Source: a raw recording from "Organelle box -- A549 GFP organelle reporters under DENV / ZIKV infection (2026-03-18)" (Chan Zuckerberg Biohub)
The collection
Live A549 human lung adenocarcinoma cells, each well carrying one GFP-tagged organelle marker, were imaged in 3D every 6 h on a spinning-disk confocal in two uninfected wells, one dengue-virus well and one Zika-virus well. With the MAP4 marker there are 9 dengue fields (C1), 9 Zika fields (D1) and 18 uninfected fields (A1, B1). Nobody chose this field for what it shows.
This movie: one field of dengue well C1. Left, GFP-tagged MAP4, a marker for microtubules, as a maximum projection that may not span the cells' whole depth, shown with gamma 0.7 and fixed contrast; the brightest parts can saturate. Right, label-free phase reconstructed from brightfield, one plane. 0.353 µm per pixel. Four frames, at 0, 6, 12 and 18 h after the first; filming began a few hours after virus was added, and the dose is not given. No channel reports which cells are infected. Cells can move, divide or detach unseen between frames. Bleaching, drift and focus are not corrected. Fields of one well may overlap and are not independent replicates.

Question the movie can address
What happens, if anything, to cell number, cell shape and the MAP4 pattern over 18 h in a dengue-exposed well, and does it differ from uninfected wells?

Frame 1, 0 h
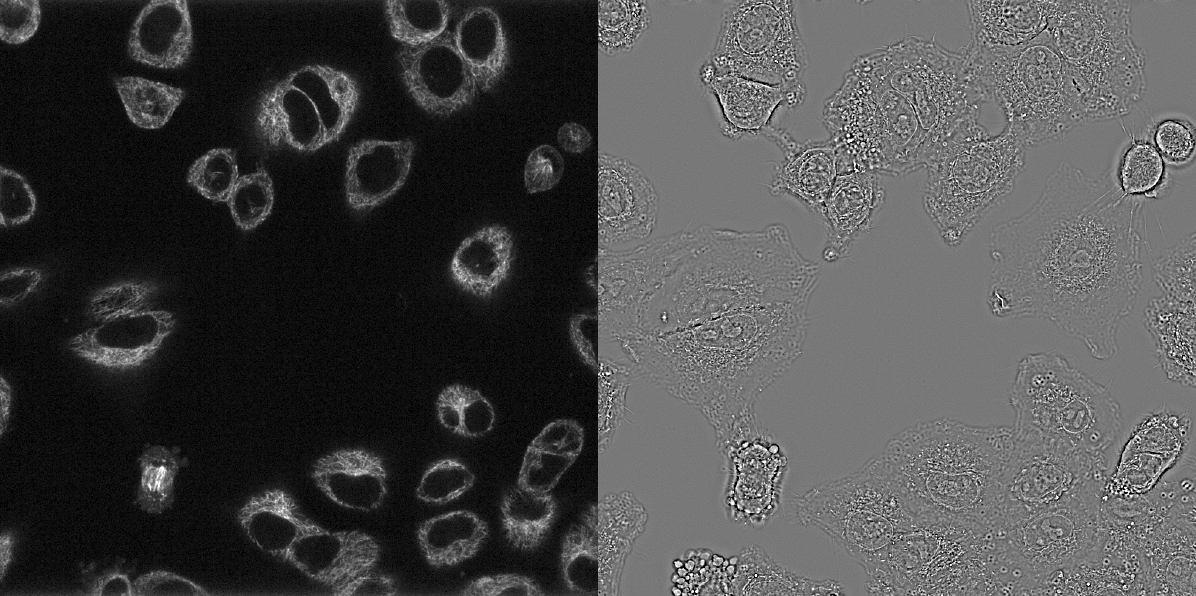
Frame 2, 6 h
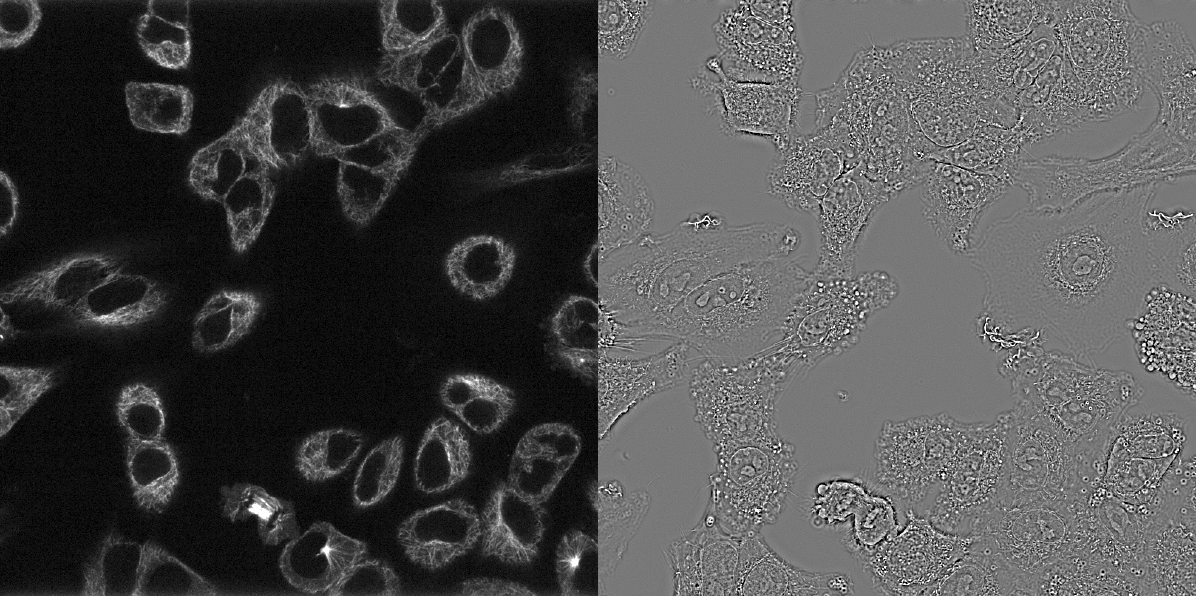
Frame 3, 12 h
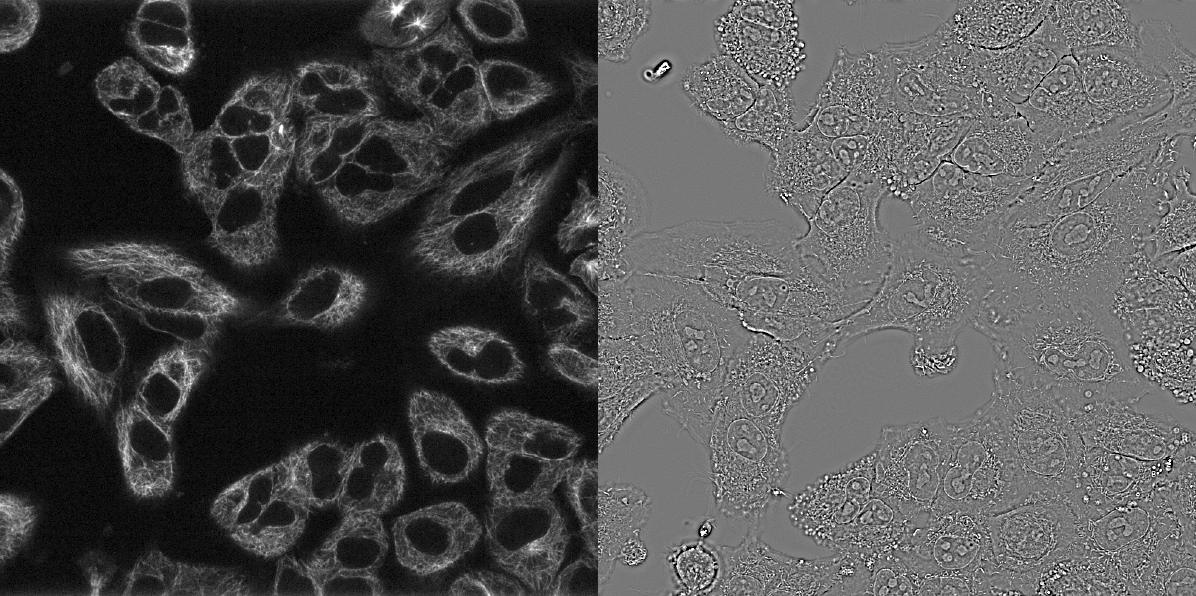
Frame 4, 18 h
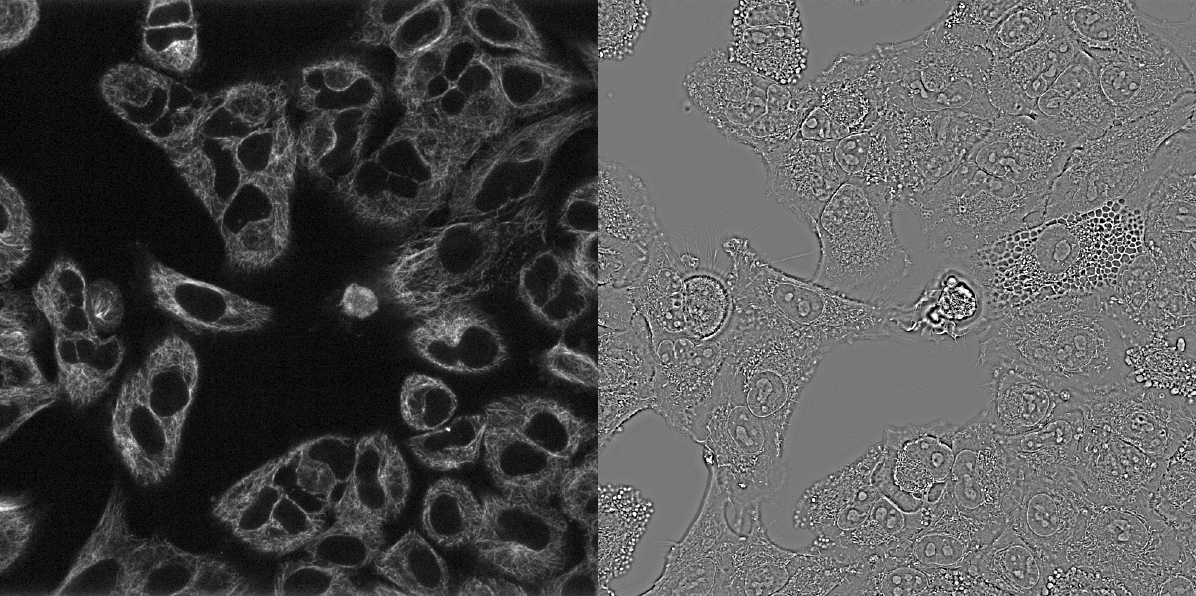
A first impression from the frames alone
One cell fills with foam-like vacuoles while keeping its nucleus and microtubules. At 18 h phase shows densely packed vacuoles through most of the cytoplasm around an intact nucleus, and MAP4 filaments persist but look loose and looped. The probable same cell at 12 h showed no foam, so the change took under 6 h. Known: Zika virus can swell ER into vacuoles before a paraptosis-like death, and blocked endosome traffic gives similar foam. Inference: the surviving filaments argue against a late dying cell and suggest vacuoles displace microtubules. No such cell was noted in the five other fields compared, so it is rare, and infection of this cell is unknown.

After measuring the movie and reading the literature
One lung cell turns to foam
In a well exposed to dengue virus, one flat lung cell out of roughly 275 looked at filled with tiny watery bubbles in under six hours while keeping its nucleus and microtubules, but nothing here shows whether that cell was infected or whether the virus caused it.

Whether dengue caused this is untested: no channel marks infected cells, nothing labels the vacuole membrane, and there is one example, 1 of roughly 275 nuclei in six fields.

What is seen is clear. A thinly spread cell, followed by eye through its position and its large nucleolus, has smooth cytoplasm at 12 h and a honeycomb at 18 h around an intact nucleus. Dark compartments cover 31% of its cytoplasm at a strict cut, against 3.5% of the same outline at 12 h, 10-14% of ordinary cells and 19% in the Zika field. A looser cut that I used first, giving 60%, failed this control and is withdrawn. The contents are darker than background while dense nucleoli are bright, so they are watery rather than fatty.

The MAP4 channel gives a separate check. It follows the walls and avoids the compartments, with correlation 0.25; this region at 12 h gave -0.035 and seven other cell regions between -0.10 and +0.10. Two controls lie 3-4 null SDs from zero, so I rely on the comparison between cells rather than on the shift null. Phase is one plane and MAP4 a projection; neither would create a honeycomb in one cell beside sharp neighbours, but together they cannot exclude fluid pockets under the cell. Filaments persist, bundled left and sparse right. This is not a late dying cell; the movie ends before its fate.

A closed-wall detector scored 87 here, and 85-86 when the foam was pasted into three other fields. The next real score, 62, was a blebbing Zika-well cell, different by eye; all others were 12-37. Half-contrast foam would be missed. There was no second case in three dengue fields (about 174 nuclei), one Zika field (about 41) or two uninfected fields (about 60). These counts show no difference between conditions.

Mechanism is inference. In Zika infection, ER-derived vacuoles and paraptosis-like death are described; the original study could not be opened. A549 cells can also fill with macropinosome-derived vacuoles within 4 h of a drug. I rate ER and endosomal or macropinocytic origins equal. Fully dengue-infected A549 cells showed no obvious change of shape at 28 h, so foam is not a usual dengue effect, and stress in this one cell is likelier than virus.

The first reader's description holds, apart from 'looped', which I could not measure. Displacement of microtubules fits MAP4 avoiding the vacuoles; the viral, ER-based reading cannot be told from others. No paper accompanies the record. What remains new is one clean live example of a known kind of vacuolation. Counting all 36 fields, the z-stacks, and staining for viral antigen, ER and LAMP1 would decide it.

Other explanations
1. Fluid pockets under the cell or dilations of its basal membrane: about 6%. Also give low-density polygons and sparse MAP4; neighbours in the same medium show none. Needs z slices.
2. Artefact of phase reconstruction, plane choice, projection or overlay: about 2%. Neighbours are sharp in the same plane, and separately acquired GFP follows the walls.
3. Lipid droplets: about 2%. Should be bright like other dense bodies; these are dark.
These and the 90% sum to 100% for what the foam is. A separate question is cell state: late necrosis or apoptosis about 10%, since the nucleus, nucleolus and filaments persist; an early stage of eventual death is open because the movie ends. An effect of the nearby shrunken body cannot be tested.

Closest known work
Nearest opened: PMC7508361, passages: Zika-infected human myoblasts show strong vacuolization and paraptosis-like death, by electron microscopy at 48 h. Same: flavivirus culture, extensive vacuoles, ER involvement proposed. Differs: infection shown, other virus and cell type. Left as new: only one live A549 example in a dengue well, with MAP4 seen between vacuoles.
PMC9267113, passages: A549 vacuolation at 4 h with Jaspine B, by macropinocytosis. Same cell line and speed; drug-induced.
PMC6971992, passages: review of ER-derived vacuoles in Zika infection, citing Monel 2017. PMC5470047 (Monel 2017): could not be opened.
PMC3966871, passages: dengue-2-infected A549, no obvious morphological difference at 28 h.
PMC11496782, opened: label-free Japanese encephalitis virus in Vero; perinuclear convoluted membranes, not foam.
PMC8699624, opened by keyword: Zika and microtubules; no match for vacuoles or A549.
Abstract only: PMC8121593, dengue exposure vacuolates monocytic phagocytes; PMC10803372, rapid vacuolation through PIKfyve inhibition.

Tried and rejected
The 60% area fraction and 223-vacuole count failed their control: ordinary cytoplasm gives 65-76% at that cut. Dropped as evidence; a stricter cut separates.
Simple dark-blob density gave 57 for the foam and 61 for a Zika cell; replaced. The strict closed-wall detector found 18 compartments in all in the main 18 h frame and scored 8 in spike-ins; replaced by a relaxed version chosen after seeing the foam cell.
A first outline was misplaced by display scaling. Phase cross-correlation gave meaningless drift. A GFP background box in a check lay on the shrunken body. Checks ended in code errors after the outputs used.

